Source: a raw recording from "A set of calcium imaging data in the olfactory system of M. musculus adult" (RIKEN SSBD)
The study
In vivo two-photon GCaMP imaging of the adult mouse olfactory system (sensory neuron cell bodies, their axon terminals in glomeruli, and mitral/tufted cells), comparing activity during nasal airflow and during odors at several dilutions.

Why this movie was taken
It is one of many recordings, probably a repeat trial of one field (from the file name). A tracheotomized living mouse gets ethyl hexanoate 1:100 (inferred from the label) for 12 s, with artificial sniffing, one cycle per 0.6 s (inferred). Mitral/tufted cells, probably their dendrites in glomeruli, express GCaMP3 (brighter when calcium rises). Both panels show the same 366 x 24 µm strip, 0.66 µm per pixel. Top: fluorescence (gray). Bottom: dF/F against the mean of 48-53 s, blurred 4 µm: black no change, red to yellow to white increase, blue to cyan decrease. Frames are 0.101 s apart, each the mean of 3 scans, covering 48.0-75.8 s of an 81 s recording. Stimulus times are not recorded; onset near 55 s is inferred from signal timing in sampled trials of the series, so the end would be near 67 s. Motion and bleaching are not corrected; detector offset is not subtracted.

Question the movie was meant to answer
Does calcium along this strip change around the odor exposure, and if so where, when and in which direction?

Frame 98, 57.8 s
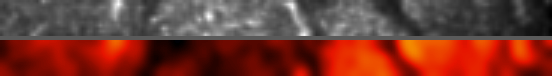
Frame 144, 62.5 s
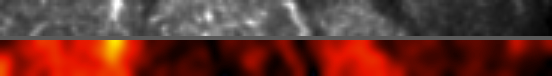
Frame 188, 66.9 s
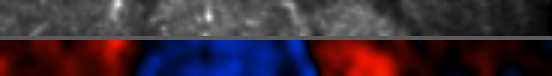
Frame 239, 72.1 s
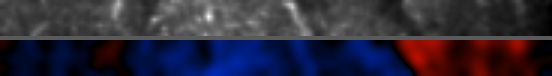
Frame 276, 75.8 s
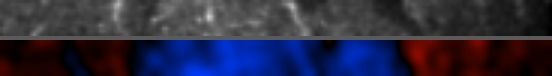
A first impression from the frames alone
Calcium jumps in the neuropil as odor drive to the flank stops. Seen: as the flank loses its surge and returns to baseline at 66.9-67.1 s, the neuropil rises within a few frames (about 15% to 37% in the notes) and stays high through 68.6 s, while the far region dips below baseline. An increase at stimulus end is not explained by slow indicator decay. Established: removing inhibition can depolarize mitral and tufted cells, and some glomerular glutamate input outlasts odor. Inference: each odor sniff may have imposed inhibition on this neuropil that is now missing, so the off jump would be the neuropil's usual between-sniff peak left uninterrupted. A flow transient from valve switching or off-responding receptor neurons are alternatives.

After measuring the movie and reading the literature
Odor's end briefly lifts one glomerulus-like patch
When a 12-second odor stops, one already excited patch of the mouse olfactory bulb rises from its last dip and stays high for about 1.5 to 2 seconds while its neighbours do not, in four of four trials of one field, but in only two of the four is the level clearly higher than the patch's own earlier fluctuations would predict.

The decisive tests for a release from inhibition could not be run: no blank switch, GABA block, receptor-terminal imaging or varied odor duration exists here. A matched control that could be run weakened the claim.

What is seen. During 12 s of ethyl hexanoate the left flank fires with each of 20 sniffs, the centre follows airflow throughout, the far patch adapts in about 5 s, and the neuropil patch rises late and stays high. After the last flank surge the neuropil climbs from 0.13-0.20 to 0.37 in main-movie frames 186-192, holds near 0.30 for 1.6 s, half-falls at 69.3 s and ends below baseline. The rise from the last trough and the plateau occur in four of four trials of this field; the far patch dips in four of four.

How unusual it is. Much of the rise is the patch's ordinary upstroke between sniffs. It exceeds all five preceding upstrokes in three of four trials. Against the declining trend the level is raised in four of four, but against trend-matched sham offsets it stands out in three of four with an 8-cycle trend and in two of four with shorter ones; the main movie is the clearest.

What is inferred. I still slightly favour slow excitation outlasting the odor plus a dip imposed by each odor sniff (0.42), because the level holds for two to three sniffs rather than falling after one last late peak. Late, slow excitation without inhibition is close behind (0.35). It fits the lag behind the flank, which is 146-162 deg in three trials but 113 deg in the main movie, and published evidence that suppression usually mirrors reduced glutamate input. The plateau may also keep fluctuating against the airflow rhythm in three trials, which release from odor-driven suppression does not predict. Map resemblance does not discriminate.

Could processing make it? Each frame averages three scans, leaving about six samples per sniff; this blurs phase and peak height but cannot create a 1.5 s plateau. The 4 µm blur mixes patch edges, the unsubtracted offset shrinks dF/F, and the colour decoding is approximate. The narrow strip hides other glomeruli and the excerpt stops at 75.8 s. Motion and saturation do not explain it, and the gray panel agrees.

The nearest paper opened, PMC13066794, reports OFF activity in mouse mitral/tufted glomeruli and proposes release of inhibition. What remains new is a sniff-resolved example in one patch of one field. The source paper was not readable.

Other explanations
1. Late, slow excitation alone: sensory or multisynaptic input that peaks late in each sniff and persists, without inhibition. 0.35. For: the 113-162 deg lag can be a delay; the rise in FOV1_2 and FOV1_3 is within earlier fluctuations for short trends; PMC8059884 reports slow inputs outlasting odor and suppression that mostly mirrors glutamate. Against: simple decay predicts a fall after the last late peak, whereas the level holds for about 1.5 s in 4/4.
2. Lateral antagonism with the far region or intrinsic rebound. 0.10. For: post-odor r about -0.9 in 4/4. Against: far is near baseline for the last 6 s of odor; crossing times do not line up; slow opposite drifts produce such r.
3. Airflow or valve transient. 0.08. Against: the airflow-following centre changes only -0.008 to +0.041 against its 8-cycle trend, mixed in sign. Not excluded: FOV1_3 (+0.041) lies just above its shams and main (-0.008) just below; no blank.
4. Motion, focus, bleaching or display. 0.05. Against: checks.

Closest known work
Nearest: PMC13066794 (opened as passages). Same: mouse M/T glomerular dendrites, OFF activity lasting seconds, suppression of ON glomeruli after odor, release of odor-evoked inhibition proposed, and transition from ON excitation to OFF activation mentioned. Differs: awake, GCaMP6f, 5 s odors, population anticorrelation. Left as new: only the sniff-resolved description, in one patch, of an OFF rise that continues the between-sniff state.
PMC8059884 (passages): glutamate onto MT dendrites, slow inputs outlasting odor; no OFF rise in passages read.
PMC6397952 (passages): M/T spike responses to concentration decrements.
PMC4219419 (passages): occasional mitral off-responses, none in almost 1000 tufted-odor pairs.
PMC3578271 (passages): offset-locked juxtaglomerular responses.
PMC8127944 (passages): cites rebound after inhibition in tufted cells.
PMC3610170 (passages): sniff bursts at offset can mimic OFF responses; sniffing here is artificial.
PMC8578712 (passages): glutamate drive under receptor block; no OFF test in passages read.

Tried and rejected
Motion or defocus at offset. Display scaling: gray panel agrees. My first sham test (28/28 negative) is withdrawn as a control for the trend-corrected step: trend-matched shams reach +0.104 to +0.115 and cut the count to 3/4 or 2/4. My first map test shared a subtrahend; the corrected test does not separate a between-sniff source from the ordinary response map. Antiphase in all four trials: rejected, 113 deg in main. Sniff rhythm vanishing from the plateau: not supported in three of four, unresolved. Coupling from r about -0.9: rejected as evidence.

